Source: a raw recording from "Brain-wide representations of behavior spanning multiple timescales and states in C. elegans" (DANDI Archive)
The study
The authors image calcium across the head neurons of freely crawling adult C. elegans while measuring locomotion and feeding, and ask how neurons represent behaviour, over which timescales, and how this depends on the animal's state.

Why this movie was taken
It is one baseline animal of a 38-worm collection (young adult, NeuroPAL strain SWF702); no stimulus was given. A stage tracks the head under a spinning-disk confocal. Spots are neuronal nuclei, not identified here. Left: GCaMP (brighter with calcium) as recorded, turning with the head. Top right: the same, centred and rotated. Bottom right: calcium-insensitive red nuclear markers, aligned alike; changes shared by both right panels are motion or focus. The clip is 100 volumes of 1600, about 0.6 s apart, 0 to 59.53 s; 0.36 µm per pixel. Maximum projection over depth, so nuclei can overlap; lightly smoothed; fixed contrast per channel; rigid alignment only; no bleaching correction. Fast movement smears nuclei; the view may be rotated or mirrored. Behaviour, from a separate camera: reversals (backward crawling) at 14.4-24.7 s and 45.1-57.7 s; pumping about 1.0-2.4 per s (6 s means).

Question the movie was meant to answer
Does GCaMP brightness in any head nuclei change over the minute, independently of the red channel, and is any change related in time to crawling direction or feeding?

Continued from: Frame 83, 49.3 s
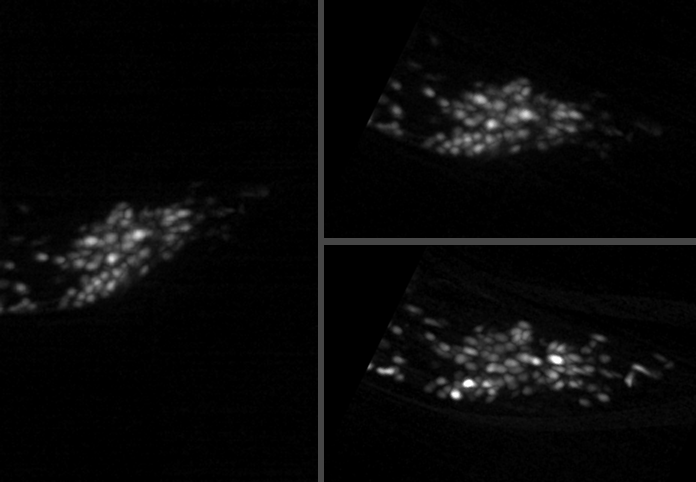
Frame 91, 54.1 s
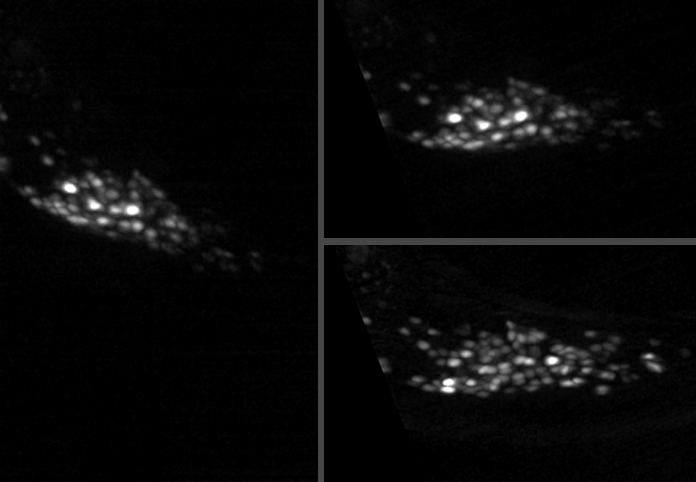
The worm keeps crawling backward, and neurons behind its nerve ring now repeat the calcium rise seen in the first reversal. The cell nearest the ring and the likely original candidate both climb at 49.9-50.5 s, about 5 s after onset, and are round and bright from 51.7 s, so overlap from smearing is not the main explanation. A less bright neighbour lies between them, resembling the earlier trio. A nucleus at the rear of the ganglia rises with them, from 49.9 s to the top of the display range by 52.3 s; its GCaMP gains far more than its red. It may be the one that was bright around 25 s. A second nucleus close beside it is resolved at 52.9-53.5 s. Red signal at all these positions stays moderate.

In the forward-related pair's region one cell stays moderately bright, while its noseward partner is down to about a third of its level before the reversal. This supports opposite calcium changes in two groups across both reversals. AVA or AVE would fit the rising cells, but none is identified.

The neck keeps its probable dorsal bend, more pronounced by 53.5 s. Streaks along the head axis in both channels at 51.1 s fit a fast backward movement, and the rise outlasts them.

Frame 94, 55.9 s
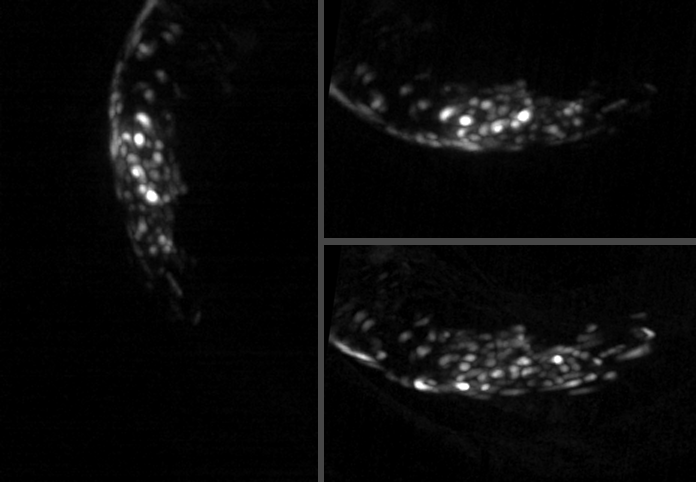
The worm, still crawling backward, swings its head through more than half a right angle toward the cord side, probably ventrally, between 54.7 and 55.9 s. The cord stays on the outer curve, so the neck's sharp dorsal bend has opened into a broad arc but not yet become ventral. The first reversal also ended with a dorsal bend unwinding before a ventral turn. Nuclei streak in both channels at 55.3 s, at the fastest part of the swing.

The reversal-linked group stays active: the cell nearest the ring and the likely original candidate remain bright through the swing, with only moderate red. At the rear of the ganglia a second spot accompanies the bright nucleus, without matching red, but on its dorsal, noseward side at 55.3 s and, drawn out, behind it at 55.9 s. These may be different cells, and a second nucleus was already visible beside the bright one at 52.9-53.5 s, so no late recruitment can be claimed. The forward-related pair's region shows no clear recovery.

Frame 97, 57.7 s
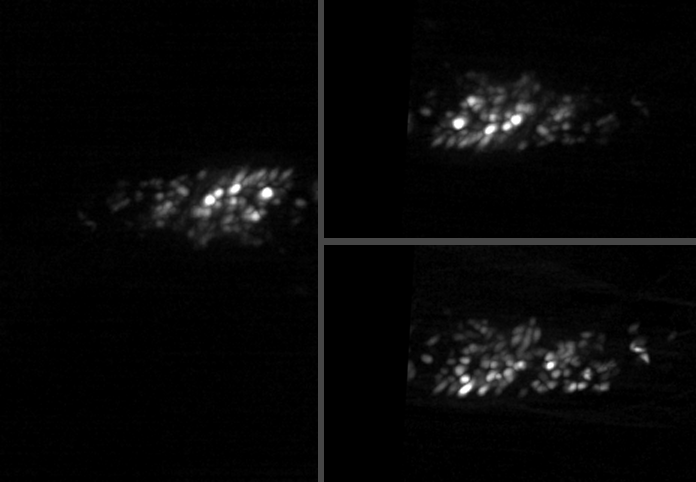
The worm ends its second reversal by carrying its nose toward the cord side, probably ventrally, through roughly a right angle in 1.8 s. The dorsal neck bend opens as the head turns, leaving the ganglia nearly straight by 57.7 s; this is a ventral swing, but not yet the tight curl of the earlier omega turn. Neck nuclei form stripes in both channels at 56.5 s, when the neck moves fast. Ventral head and neck muscles are probably taking over from dorsal ones, a similar sequence to the first reversal's end.

The reversal-linked trio is resolved in a row again at 57.7 s, all bright with only moderate red. Its calcium therefore has not clearly fallen by the end of backward crawling, as happened the first time. One rear nucleus also stays very bright. Its neighbour separates dorsally and looks dimmer, so late recruitment of a second rear cell remains unproven. The forward-related pair's region shows no clear recovery.

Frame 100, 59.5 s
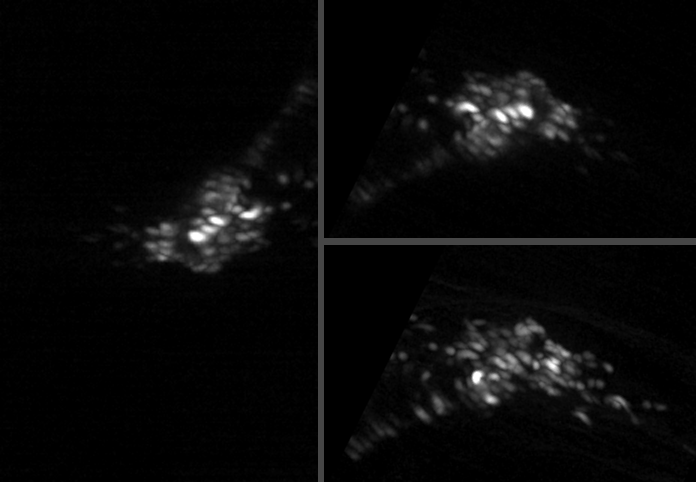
The worm follows its second reversal with another strong turn toward the cord side, probably ventral. Curved streaks in both channels at 58.3 s mark rapid sideways movement. The ganglia are still nearly straight at 58.9 s, then form an arch by 59.5 s, with the striped cord file trailing from the inner side. This resembles the start of the earlier omega turn and fits ventral head and neck muscles contracting, probably through SMDV and RIV, but the clip ends before a full curl.

The reversal-linked trio stays bright throughout without matching red, so its calcium outlasts backward crawling by at least 1.8 s. The rear nucleus also stays bright, at the top of the display range; it is drawn into an arc, so small changes in it cannot be read. The forward-related pair shows no clear recovery yet.

Over the minute, two unidentified groups therefore show roughly opposite calcium changes that follow crawling direction with a delay of seconds. Two reversals cannot prove the link. The recorded six-second pumping means are also highest in windows overlapping the reversals and turns (1.8-2.4 per s, against 1.0-1.6 otherwise), so feeding rate cannot be separated from direction as a correlate here.

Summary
Head ganglia clustered around the nerve ring convert sensory and internal signals into crawling direction and head bending. Calcium entering active neurons reaches the nucleus, so GCaMP reports this activity with a lag of about a second or more. The unstimulated worm undulated its head until a reversal at 14.4-24.7 s, made what looked like a ventral omega turn at 25-28 s, then travelled outside any reversal with repeated bends. A second reversal at 45.1-57.7 s ended in another strong turn, probably ventral and unfinished at 59.5 s.

A pair of neurons behind the ring, away from the cord, was bright early, dimmed after the first reversal began, was prominent again from about 30 s, and dimmed again from 45.7 s, mainly through its noseward member. A trio nearer the cord stood out from 18-22 s, had faded by about 35 s, and strengthened again from about 50 s, remaining bright to the end. A rear nucleus rose in both reversals. Command-like circuits switching between opposed states could produce this, but no cell is identified.

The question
For crawling direction the answer is a qualified yes. GCaMP changed in some nuclei without matching red changes. The trio's original cell rises from 18.0 s, is at its brightest through 26.5 s, and is clearly lower by 34.9 s; the small dip at 27.7 s is shared with red. It climbs again by 50.5 s. The pair is prominent at 30-44.5 s. Its noseward cell loses about half its signal within 3 s of the first reversal and about two thirds within 7 s of the second, while the other loses roughly a quarter. Two other animals of the collection also show some nuclei dimmer and others brighter in reversals than in forward travel. Still, two reversals here, each associated with bending and turning, cannot prove a link to direction itself, and overlap, smearing and the display ceiling limit cell matching and peak sizes.

Feeding is not resolved. Pumping is not visible, but its recorded six-second means were highest (1.8-2.4 per s) in windows overlapping reversals and turns, so a cell following one would appear to follow the other. In another feeding animal of the collection pumping was not consistently higher in reversals, so the overlap may be particular to this clip.

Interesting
First, the trio became obvious about 3.5 s into the first reversal and 5 s into the second, and remained bright after each ended. It may maintain a backward state or prepare the turn, although GCaMP kinetics also add delay. Confidence is moderate. Tracked GCaMP/red ratios across many reversals, followed by optogenetic silencing of NeuroPAL-identified cells, would test this.

Second, a rear nucleus climbed gradually through the first reversal and from 49.9 s in the second, remaining bright into the turn. It seems to join the reversal-linked group, and could link reversal to turning. A nucleus noseward of the ring rose only briefly, at 25.3-26.5 s, within the omega turn. Confidence is moderate for the rear cell's rise and low for its role, because crowding makes identity across events uncertain, and low for the noseward cell, seen once. Comparing reversals with and without turns would separate these roles.

Third, the two members of the pair behaved differently in both reversals, and neither was prominent during the omega turn. In other work AVB and RIB are active in forward runs, but RIB is also active in sharp turns (PMC8570696), so a cell that stays dim in the turn fits AVB better; this is a guess. The pair's fluctuations between 35 and 44.5 s did not follow head curvature. Confidence is moderate for the difference between members and low for identity. Three-dimensional segmentation with NeuroPAL identification would test this.

